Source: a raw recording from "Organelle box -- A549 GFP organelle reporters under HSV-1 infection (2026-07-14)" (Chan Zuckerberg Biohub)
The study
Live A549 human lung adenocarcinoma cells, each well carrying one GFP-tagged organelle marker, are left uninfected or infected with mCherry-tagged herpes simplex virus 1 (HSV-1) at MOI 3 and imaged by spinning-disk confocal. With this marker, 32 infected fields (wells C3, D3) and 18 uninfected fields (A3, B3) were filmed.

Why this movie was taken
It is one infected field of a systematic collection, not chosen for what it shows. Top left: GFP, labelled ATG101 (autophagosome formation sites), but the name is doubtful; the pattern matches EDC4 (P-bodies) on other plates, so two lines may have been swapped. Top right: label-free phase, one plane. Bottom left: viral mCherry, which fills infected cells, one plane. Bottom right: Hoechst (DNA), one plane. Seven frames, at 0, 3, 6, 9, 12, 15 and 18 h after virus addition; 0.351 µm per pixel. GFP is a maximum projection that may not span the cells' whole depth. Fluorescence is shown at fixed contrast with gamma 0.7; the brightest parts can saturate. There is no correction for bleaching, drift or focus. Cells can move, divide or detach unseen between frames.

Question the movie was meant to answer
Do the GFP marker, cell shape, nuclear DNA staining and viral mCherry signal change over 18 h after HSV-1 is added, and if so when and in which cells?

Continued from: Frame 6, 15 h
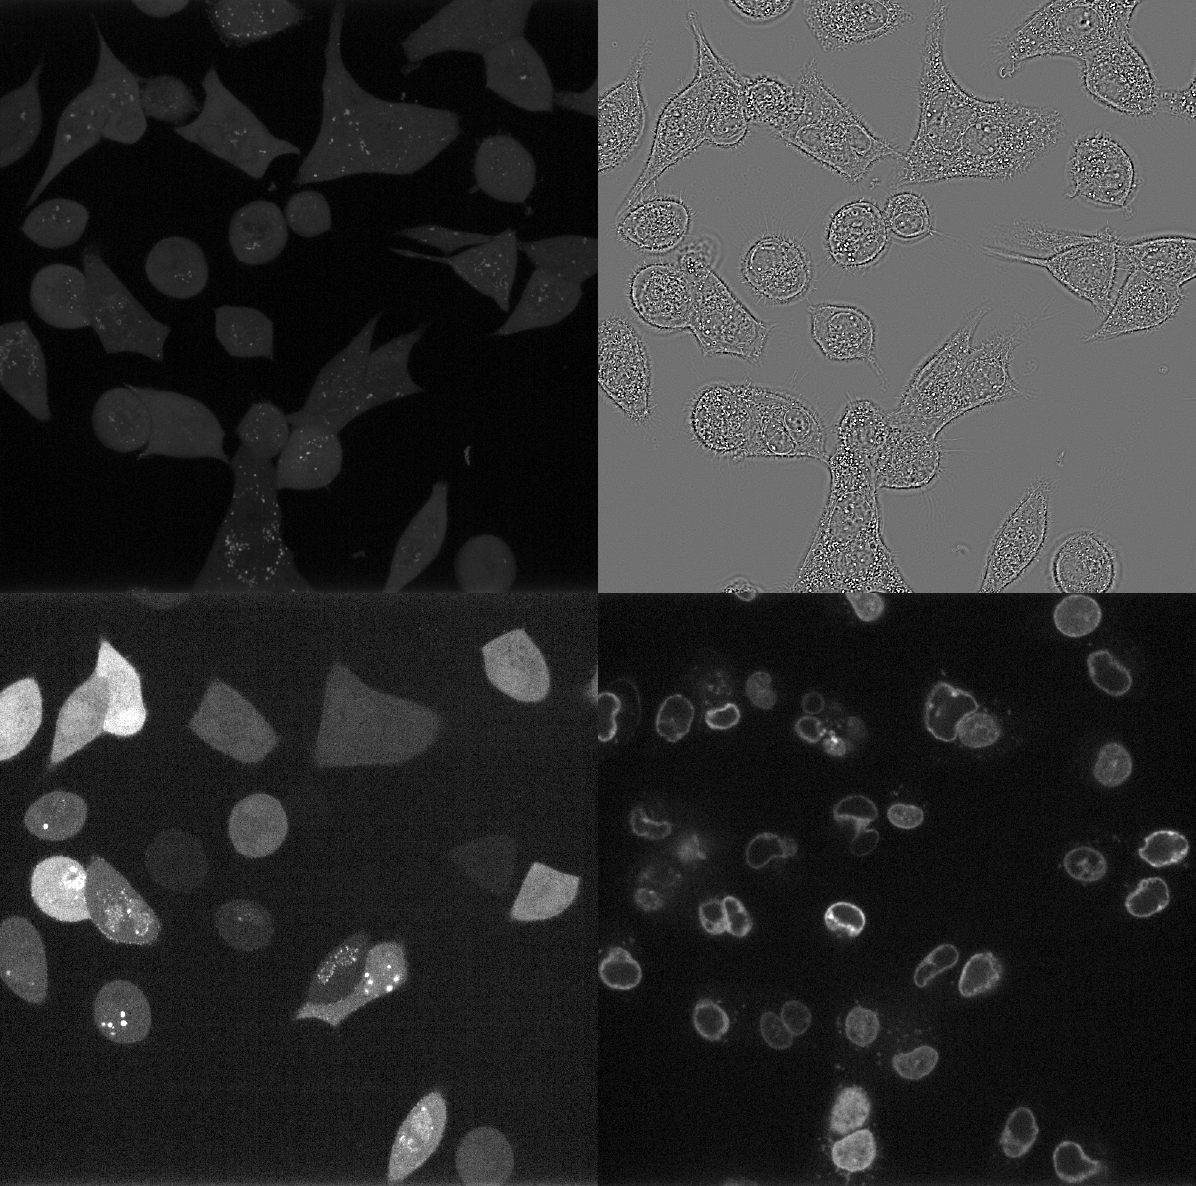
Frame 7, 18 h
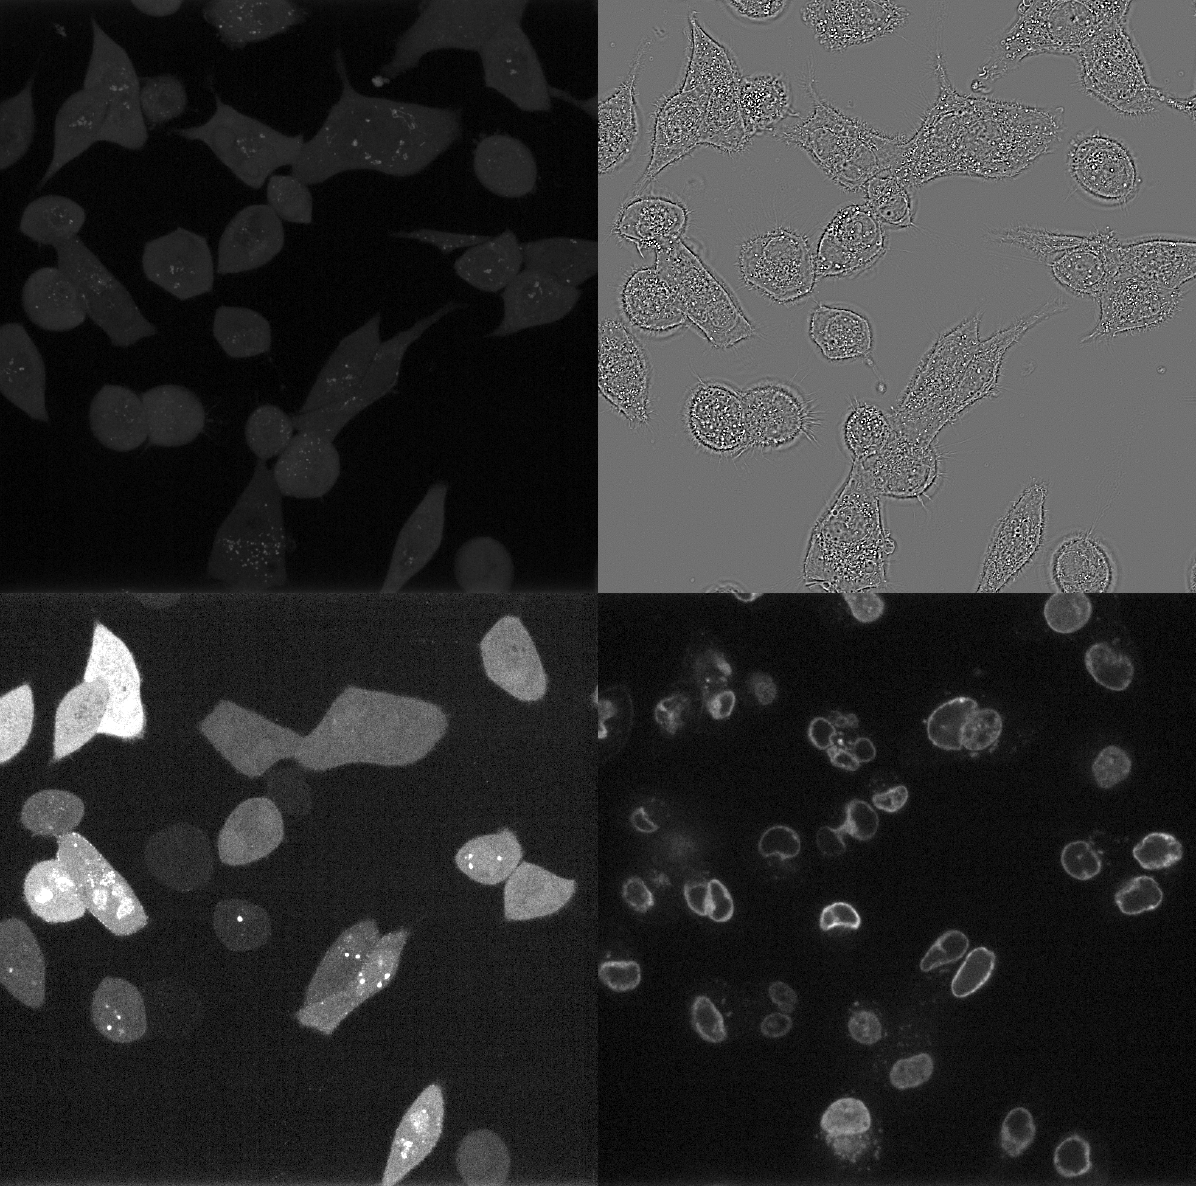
HSV-1 infection is both spreading and maturing: two more cells show faint mCherry, bringing the total to about 22. One is the former central spindle cell, which rounded by 12 h and whose chromatin has now hollowed to a rim, so rounding came hours before its clear reporter signal. The triangular right-hand cell rounded and went from faint to strong, with large mCherry foci over its nucleus as its mottled chromatin cleared to a rim, tying reporter onset to probable replication-compartment growth.

In the punctate binucleate left cell, the clusters over both nuclei have grown into broad, lobed mCherry bodies within the hollows. In the central right pair, the later cell's fine puncta have become two large foci, repeating its neighbour's 9 h sequence. Viral protein may be coalescing inside enlarging compartments.

The broad fused cell now meets the cell with the multilobed nucleus. Their mCherry levels are close, but a step in GFP persists at the contact and the broad cell has more mCherry with less GFP, so their cytoplasms have not visibly mixed.

The flat lower cell has narrowed but remains mCherry-negative, unrimmed and rich in GFP puncta. Puncta also persist, some clustered, in positive cells, so infection has not abolished them.

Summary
HSV-1 enters A549 cells, expresses its genes in the nucleus and takes over that space for replication. These cells did so asynchronously, as in other work where onsets differed by more than 3 h [PMC5671993]. No mCherry was detectable at 0 or 3 h. About 5 cells were positive at 6 h, 11 at 9 h, 17 at 12 h, 20 at 15 h and 22 at 18 h, some barely so. In many positive cells, patchy chromatin gave way to rims or crescents around hollows, as expected if viral replication compartments displaced host DNA; this was visible from 6 h and common by 9–18 h. In some nuclei, fine mCherry puncta became fewer, larger foci or lobed bodies. Many cells rounded on retraction fibres by 6–9 h, including mCherry-negative ones, and some later re-spread. Two pairs of daughter cells apparently rejoined by 3 and 6 h, and two upper cells probably fused by 15 h. About eight cells stayed mCherry-negative to 18 h, among them a flat lower cell, unrimmed and rich in GFP puncta. Late onsets could reflect delayed first infections or secondary spread; the movie cannot separate them.

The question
Largely yes. Viral mCherry clearly rises from 6 h, cell by cell. Nuclear DNA clearly changes from 6 h, mostly in cells that are or become positive, although rims can appear without mCherry. Shape changes strongly: cell cover fell from about 60 to 30% of the field, and also fell in two other infected fields, while three uninfected fields filled to 83–97%. Rounding therefore goes with exposure to the virus, though it is partly reversible and often precedes or lacks the reporter. Diffuse GFP fell to about half by 18 h, in negative cells too, but ended at 85–130% of its start in uninfected fields; bleaching alone does not explain this, and host shutoff may. Puncta persist in both classes, coarsen or cluster in some positive cells at 15–18 h, and briefly become threads in a few positive cells from 12 h. The marker's doubtful identity prevents a pathway conclusion.

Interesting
1. Fine mCherry puncta over the nucleus became large foci in the central right cell (6–9 h), then in its neighbour (15–18 h), while other bright cells stayed diffuse. Viral assemblies may coalesce within replication compartments, or the tagged protein may aggregate, as some tagged VP26 capsid proteins do [PMC3432071]; the tag here is unknown. The sequence is fairly certain, its meaning is not. Frequent z-stacks with ICP8 and capsid staining would test this.

2. The probable upper fusion contains one rimmed and one mottled nucleus at 15 and 18 h, despite uniform mCherry. Nuclei sharing cytoplasm may progress independently. Confidence is moderate, since tight overlap remains possible. Membrane labelling, photobleaching across the contact and gB-deficient virus would test fusion; ICP8 staining would stage each nucleus.

3. The elongated right-hand cell has had rimmed chromatin since 9 h but no clear mCherry through 18 h. It may replicate virus with a weak or lost reporter, or its chromatin may reflect stress. The mismatch is fairly secure, though mCherry is a single plane. ICP4 and ICP8 staining plus viral-DNA FISH would distinguish these.

